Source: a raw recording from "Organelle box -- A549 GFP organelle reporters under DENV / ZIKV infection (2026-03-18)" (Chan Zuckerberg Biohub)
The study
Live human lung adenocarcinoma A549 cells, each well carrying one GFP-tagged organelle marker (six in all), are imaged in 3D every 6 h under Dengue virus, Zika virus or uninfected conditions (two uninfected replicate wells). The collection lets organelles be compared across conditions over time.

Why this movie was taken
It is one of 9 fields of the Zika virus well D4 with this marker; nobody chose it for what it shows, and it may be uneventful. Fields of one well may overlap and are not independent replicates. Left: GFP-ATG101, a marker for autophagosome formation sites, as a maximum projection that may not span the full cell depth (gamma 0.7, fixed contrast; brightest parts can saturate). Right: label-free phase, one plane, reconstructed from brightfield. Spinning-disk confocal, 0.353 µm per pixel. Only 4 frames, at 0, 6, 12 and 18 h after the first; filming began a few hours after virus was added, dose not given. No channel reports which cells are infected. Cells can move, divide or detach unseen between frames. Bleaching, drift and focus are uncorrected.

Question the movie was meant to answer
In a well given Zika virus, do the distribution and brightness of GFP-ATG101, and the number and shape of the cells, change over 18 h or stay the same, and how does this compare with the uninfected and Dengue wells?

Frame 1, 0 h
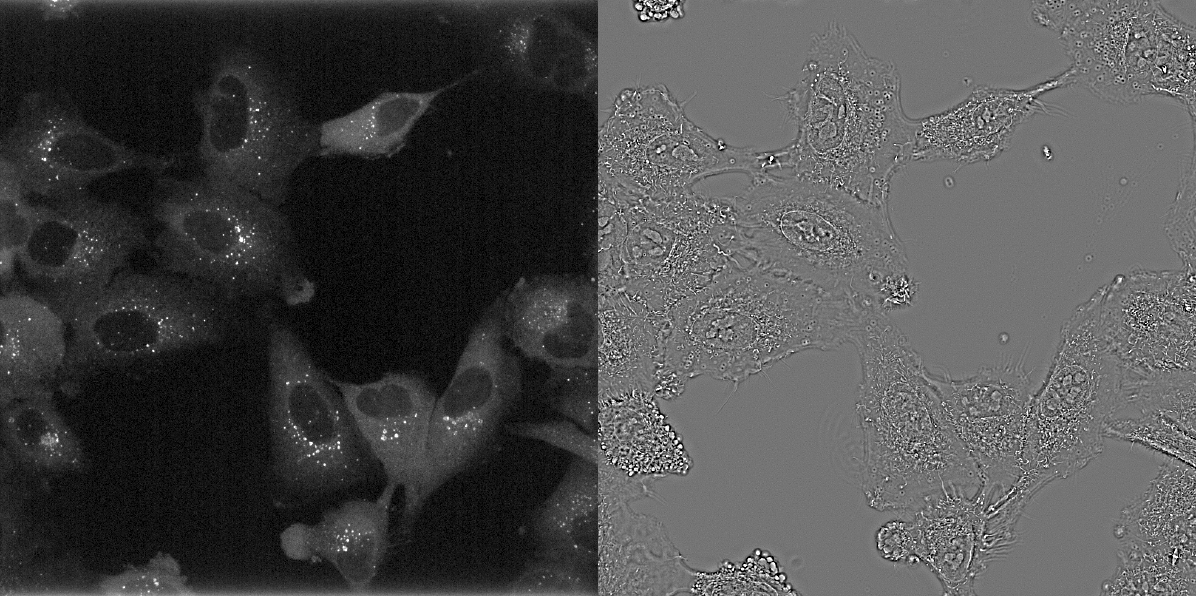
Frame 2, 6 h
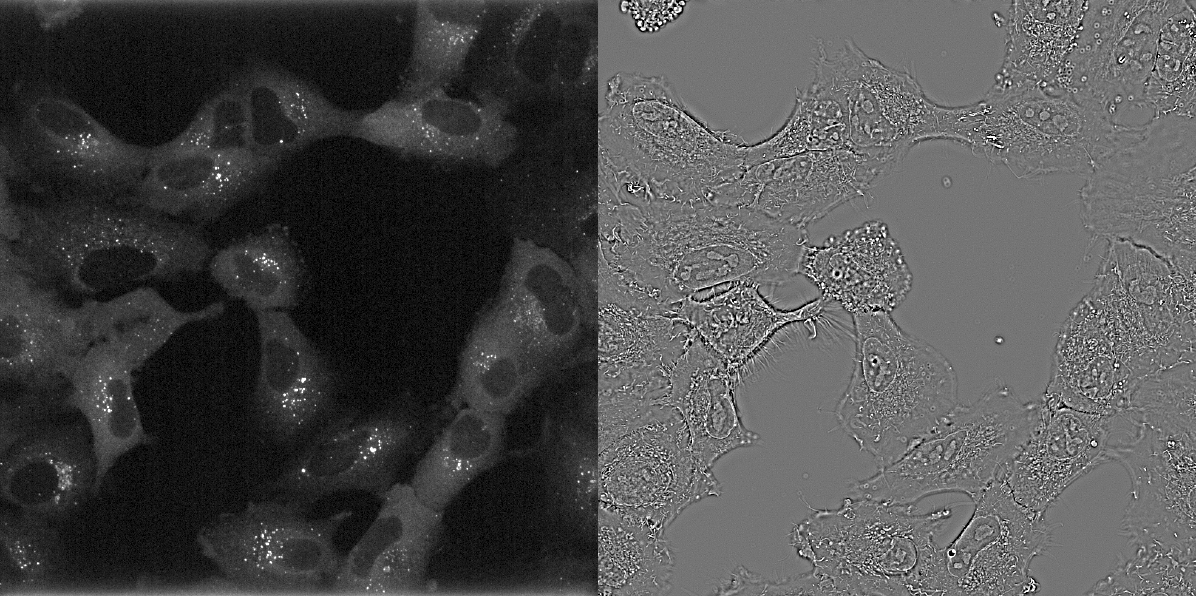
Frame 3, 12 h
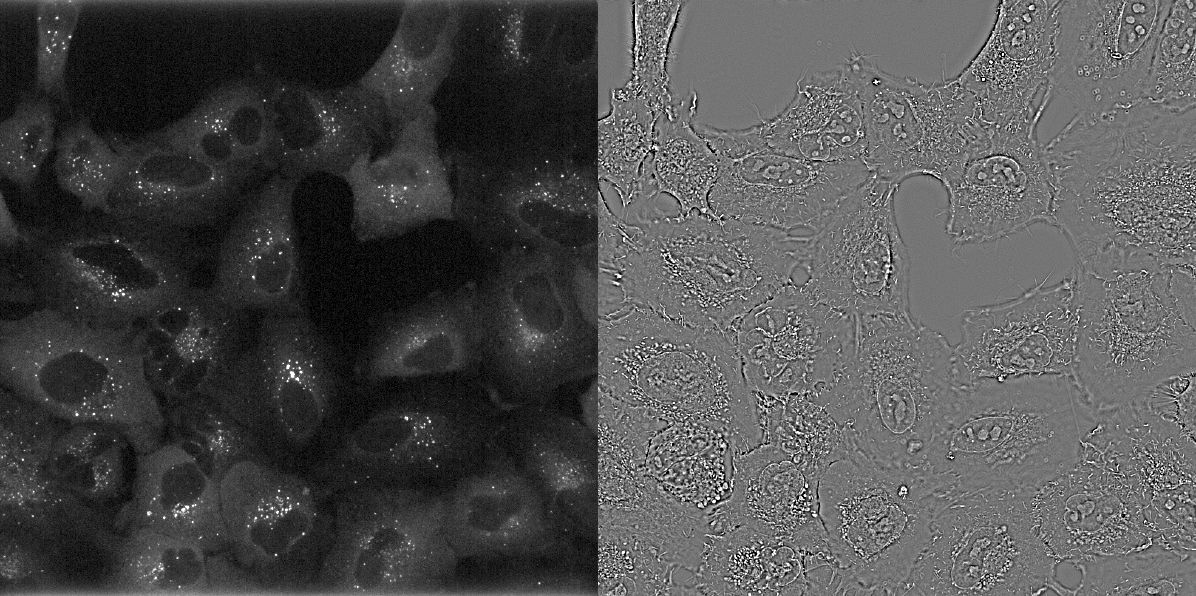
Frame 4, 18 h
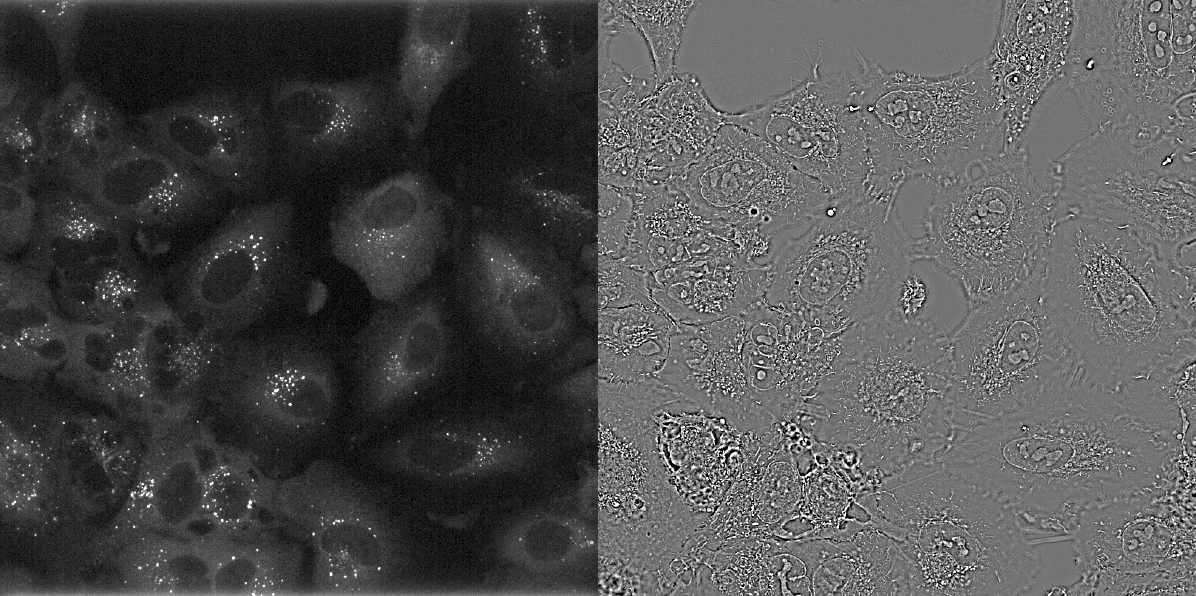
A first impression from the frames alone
Fine, crowded ATG101 puncta packed into a juxtanuclear zone embraced by several dark nuclear-like lobes. In these cells the puncta are smaller, more even and more tightly packed than the coarse, one-sided puncta of neighbouring spread cells. They fill a rounded zone bordered by dark areas, several of which hold nucleolus-like bodies in phase. A similar cell in nearly the same position at both times suggests a state lasting about 6 h. Established: flavivirus replication compartments can sit beside and bend the nucleus, and ULK1-complex sites form on ER. Inference: the tag may be recruited to, or trapped in, a remodelled ER zone. Multinucleation with a shared centrosomal region in an uninfected cell would look much the same, and uninfected wells contain lobed nuclei.

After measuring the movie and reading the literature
Dense autophagy dots beside lobed nuclei
In a Zika-exposed well a few cells pack autophagy-start dots into a round patch beside several nuclear lobes, but such lobed cells also occur in uninfected wells, the dots are not smaller, and the two Zika fields mainly show more dots, with no way here to tell infection from a difference between wells.

What cannot be tested comes first: no channel shows which cells are infected, there is one Zika well, and lobed cells were not counted per condition.

The first reader picked out cells in that well whose GFP-ATG101 dots fill a rounded zone hugged by nuclear lobes, and asked whether virus had remodelled it. The cells are there: one at 12 h and at least three zones at 18 h, with lobes carrying nucleolus-like bodies. Whether one cell persisted is unknown.

The description is partly right. Dots are not smaller (median area 2-3 pixels, neighbours 2-4) nor more even in brightness, and typical spacing is not tighter; spacing is more regular in three of four zones, and the coarsest, saturated dots are fewer. Packing is high at 25-32 dots per disc of 6.4 µm radius, but unlobed neighbours reach 27-28. Of ten very dense discs in this movie five lie by clear multi-lobed nuclei; of eleven in the second Zika field none clearly does, about three being unclear (scored by eye).

Lobed or multinucleate cells with dots beside their lobes appear in three of three uninfected fields, from the first frame. The simplest reading is multinucleate A549 cells around a shared, presumably centrosomal, organelle zone; no marker tests that.

One difference followed condition. The mean of the eight densest discs rose from 16.6 to 26.0 in one Zika field and from 17.2 to 26.4, then back to 22.9, in the other; uninfected fields moved little (16.8 to 18.9, 17.5 to 18.0, 13.0 to 14.4). It held at an absolute threshold and other radii. But once spot number per cell area was matched, it largely disappeared: 20.6 and 15.2 in the Zika fields at 18 h, against 16.5, 17.4 and 13.9 uninfected. The Zika fields thus gained detectable dots rather than tighter clustering. Dengue gave no clear separation at strict thresholds. A well difference remains about as likely as infection. A maximum projection can also stack dots from several depths, so thicker cells would look more packed; saturation and display explain part of the fine-versus-coarse contrast.

The nearest work opened shows Zika vesicles and altered ER gathered beside the A549 nucleus at the microtubule-organizing centre. It does not, in the passages read, cover ATG101. Live LC3 imaging in Zika-infected Huh7 also exists. No ATG101 report in flavivirus infection was found, and the record has no paper.

Verdict: an ordinary multinucleate shape, over a possible rise in ATG101 spot number in two fields of one well. Staining viral antigen, ER, centrosome and DNA, scored blind across wells, would decide.

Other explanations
(a) ATG101 recruited to or trapped in a Zika replication zone that bends the nucleus. For: flavivirus vesicles cluster on one side of the nucleus in A549, compartments dent it in SNB19, and phase shows a granular mass. Against: separate lobes each with nucleoli differ from one dented nucleus; lobing occurs in 3 of 3 uninfected fields; 5 of 10 dense discs here and most or all in ZIKV_5 are not beside clear multi-lobed nuclei; no tighter clustering in ZIKV_5 once number is matched. Untested: viral antigen. About 10%. (b) Infection-related rise in ATG101 spot number in all nuclear shapes: about 40%; against it, one well, ZIKV_5 falls at 18 h, and DENV_3 does not exceed uninfected at strict thresholds (15.4 versus 14.9 at 18 h, threshold 9). (c) Well difference (expression, medium, position): about 40%; similar starting values argue against a fixed gain only. (d) Crowding: foreground rose 0.44 to 0.70 and 0.48 to 0.68 in two uninfected fields with little change in packing, so not alone. (e) Focus: phase sharpness rose in ZIKV_2 (4797 to 8180) and in uninf2_1 (6565 to 9476); GFP focus and depth untested; 10-15%. (f) Projection: a maximum projection stacks dots from different depths, so a thicker or rounder cell can look more packed and more even; not testable here. (g) Saturation and fixed display explain much of the 'fine versus coarse' contrast (70%).

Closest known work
Nearest opened: PMC13288479 (passages): in A549, ZIKV and WNV vesicles with modified ER cluster asymmetrically at the MTOC, about 80% of ZIKV-infected cells by 24 h. Same cell line and juxtanuclear place; differs in staining virus and ER in fixed cells, with no ATG101 or multi-lobed nuclei in the passages read. What is left as new is only a possible rise in ATG101 spots in two fields of one Zika well. Others opened in passages: PMC8699624, ZIKV compartment by the centrosome, bean-shaped nucleus, SNB19; PMC10754076, live ER clusters converging near the nucleus; PMC12713146, live LC3 puncta in ZIKV-infected Huh7, no hit for ATG101 or A549; PMC5303270, ZIKV and DENV raise centriolar foci, no hit for multinucleate; PMC6199859, polynucleated A549 under staurosporine, reported absent from untreated cultures, unlike the uninfected wells here. PMC13517270 gave only a reference-list hit; its abstract describes an NS3-driven compartment beside the nucleus. Not opened: PMC4987534 (abstract), ULK1 puncta arise on ER; PMC5977252 (abstract), ZIKV raises LC3 dots in HUVEC.

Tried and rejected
First spot fit undercounted crowded zones (about 17 where some 35 were later found) and was replaced. AGAINST the first reader: punctum size, brightness evenness and nearest-neighbour distance do not set the lobed zones apart; lobing is not Zika-specific; dense discs do not need lobing. AGAINST my own condition difference: matching spot number per cell area removes most of it (test B: uninf1_2 reaches 17.8, above ZIKV_5 at 18 h, 15.2); ZIKV_5 falls from 26.4 to 22.9 between 12 and 18 h; at radius 12 ZIKV_5 18 h is 14.8 versus 12.8 in uninf2_1; at threshold 12 ZIKV_5 18 h is 13.5 versus 12.1 in uninf2_1; uninf1_2 briefly reaches 19.1; uninf1_5 is sparse and starts lower (13.0). DENV_3 separates poorly: radius 12 gives 13.5 versus 12.8, and its first frame already has a disc of 25, from a large cell with two nuclei. The 0.6x dimming is a rough simulation. Lobed cells were chosen by eye, not blind. No across-well statistics: one ZIKV and one DENV well.

